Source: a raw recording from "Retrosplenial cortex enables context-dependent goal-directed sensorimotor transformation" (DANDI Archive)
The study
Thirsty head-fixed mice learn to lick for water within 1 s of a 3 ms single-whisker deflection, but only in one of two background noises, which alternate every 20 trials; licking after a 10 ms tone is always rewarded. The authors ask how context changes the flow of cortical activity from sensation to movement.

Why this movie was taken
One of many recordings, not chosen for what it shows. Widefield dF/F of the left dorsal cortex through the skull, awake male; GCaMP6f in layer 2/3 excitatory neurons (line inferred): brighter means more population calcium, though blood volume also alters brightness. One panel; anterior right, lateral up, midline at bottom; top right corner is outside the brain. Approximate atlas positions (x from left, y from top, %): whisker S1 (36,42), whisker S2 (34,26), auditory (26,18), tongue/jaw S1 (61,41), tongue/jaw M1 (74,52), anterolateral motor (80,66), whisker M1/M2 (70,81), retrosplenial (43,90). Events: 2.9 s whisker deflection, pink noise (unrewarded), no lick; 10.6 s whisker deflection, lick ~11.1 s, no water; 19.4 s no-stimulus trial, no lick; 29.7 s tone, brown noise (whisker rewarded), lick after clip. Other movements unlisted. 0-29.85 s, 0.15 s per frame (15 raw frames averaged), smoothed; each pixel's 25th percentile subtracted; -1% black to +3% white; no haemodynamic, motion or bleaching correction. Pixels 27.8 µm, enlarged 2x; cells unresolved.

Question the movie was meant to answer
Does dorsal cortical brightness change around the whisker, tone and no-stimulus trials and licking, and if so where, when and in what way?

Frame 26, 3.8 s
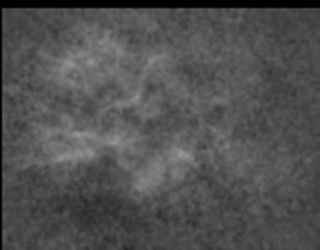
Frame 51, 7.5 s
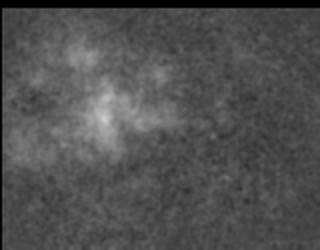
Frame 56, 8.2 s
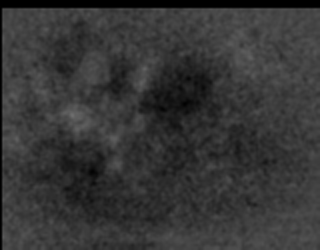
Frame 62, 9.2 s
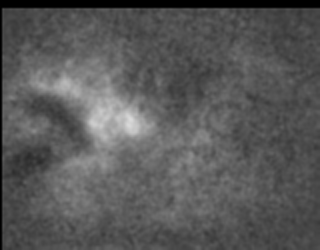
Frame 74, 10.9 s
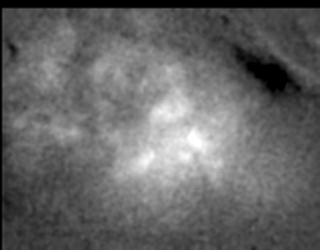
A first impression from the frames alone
The motion-like frontal deficit separates the lick and tone events from equally bright events without a lick. The sharp lateral frontal deficit is strong at 10.9, 11.3, 11.7, 11.8 and 29.9 s. Small dark marks at the far posterior edge accompany it at 10.9, 11.7, 11.8 and 29.9 s. It is absent at 3.3 s after the deflection with no lick, and at 19.5 s, when medial S1 saturates. The deficit therefore does not simply follow cortical brightness. It probably reports abrupt brain, skull or vessel displacement as the animal moves, appearing about 0.3 s before the lick and within 0.15 s of the tone. It could serve as an internal movement marker, showing that the pre-lick frontal and limb rise begins with movement rather than before it. The two events without it would then be the cleaner neuronal examples.

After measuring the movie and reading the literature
Dark frontal spot probably marks movement, not licking
A small dark spot at the outer front edge of the imaged mouse brain appears around a lick and just after a tone, but it also appears in two trials with no recorded lick and in a mouse with no calcium sensor, so it is probably a movement or blood artefact and not a brain signal specific to licking.

What drives this spot is untested: no behavioural video or raw images were available. What can be counted is where and when it appears.

Around a lick, a sharply bounded spot at the outer front edge of the field went dark within one 0.15 s frame and stayed dark, with fluctuations, for about a second. It returned in the last frame, just after a tone. Its local pattern matched across the two episodes (r = 0.82) and small posterior-edge marks changed with it. It does not simply follow cortical brightness: it persists when the rest of the cortex is dim and is missing in several bright frames, including both named events without a lick. But those two events reach only about a third to a half of the frontal brightness of the marked ones, so 'equally bright' is only partly right. Nor is an abrupt drop special in itself; larger ones occur elsewhere in cortex.

Of five other movies, two show the discrete spot. In the same mouse it follows one of three whisker or blank trials, none with a lick. In GFP mouse PB194, which cannot report calcium, it appears six times: in one no-lick trial, before one lick, and four times with no listed event. A second GFP mouse has a weak, diffuse version in three of three lick trials and at unlisted times. Two calcium mice show none. In the three movies with the discrete spot it marks 3 of 3 lick trials and 2 of 6 no-lick trials: not specific to recorded licking, though too few to exclude a preference.

The best account is a movement-linked optical artefact at the frontal border, with blood possibly contributing; a shadow cannot be excluded. No-lick episodes may hold jaw movements that missed the spout. Against a general movement marker, mouse RD054 shows strong relief-like displacement without the spot. Its absence therefore does not certify stillness.

Percentile subtraction and smoothing could not create the transient, but averaging limits timing to 0.15 s. Spot, frontal, limb and whisker-motor signals step in the same frame and only posterior marks lead, by one frame. The claim that the frontal rise begins with movement rather than before it is unresolved.

The source passages read describe no motion or haemodynamic correction and no such spot. Brain displacement with chewing and licking is already described (PMC12119086). What remains new is only this spot's place and form: a quality-control note.

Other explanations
(a) Fast blood-volume change or displacement of a large vessel or orbital venous bed: for, GFP shows it and vascular dark webs follow movement; against, one-frame onset and rapid on-off recovery in the main clip; in PB194 episodes can last over 2 s, which suits blood or sustained posture better. About 35% as a contributor, not exclusive. (b) Shadow or reflection from spout, paw, eyelid or whiskers: cannot be excluded without raw frames, about 15%. (c) Neuronal suppression: a similar patch in GFP makes it unnecessary, but GFP is a different mouse; under 5%. (d) Display or processing: see below; under 3%.
PROCESSING: averaging 15 frames blurs onset to 0.15 s and could hide lead or lag; percentile subtraction shifts each pixel by a constant and cannot create a transient; smoothing cannot; clipping truncates depth; the clip's end cuts the tone episode to one frame. Lack of registration is what would let displacement appear as dF/F.
The claim that the frontal rise begins with movement rather than before it is not resolved: patch, ALM, tjM1, limb and wM all step in frame 73; only the posterior marks lead, by one frame. 'Cleaner neuronal examples' is unproven, because displacement occurs without the patch in RD054.

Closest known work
Nearest: PMC12119086 (passages opened), GFP in mouse cortex. It says many body movements move the brain relative to the skull, that locomotion onset and chewing/licking (masseter) are the strongest drivers in the authors' experience, and that movement-linked GFP changes approach sensor size, mostly haemodynamic. Same: non-calcium fluorescence change, licking named as a driver. Differs: mainly two-photon V1/ACC, no lateral frontal patch in the passages read. Left as new: only the place and form of this patch and its count over trials. PMC8285666 (passages opened): tdTomato controls in a whisker-lick task had smaller task-related changes, some positive in midline and frontal regions; delay activity was largely attributed to movements; no abrupt dark frontal patch in the passages read. PMC13313688 (opened): source paper, patch not mentioned in what was read.

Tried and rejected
My first statement that PB192 shows no equivalent was too strong: a mask-free search found a weak recurring lateral frontal drop, so I corrected it. The main-movie mask registers dips in RD054 (-0.37 at 3.15 s, -0.53 near 8.4 s) and RD049 (-1.33 at 22.8 s); viewed as frames, these are embossed vessel/edge lines and a bright border stripe, not a dark patch. A rim-texture template did not transfer to other mice. Raw patch brightness in GFP movies is confounded by diffuse swings, so patch-minus-ring was used. The mask-free search did not rank the patch uniquely: the main clip has bigger drops elsewhere, and RD049 has many lateral frontal drops of -1.2 to -1.6%, of which only those in frames viewed were inspected. Positive patch excursions at 12.15-13.05 and 24 s in the main clip are unexplained. PB192's first frame is blank and was ignored. Literature searches found no report of the patch.

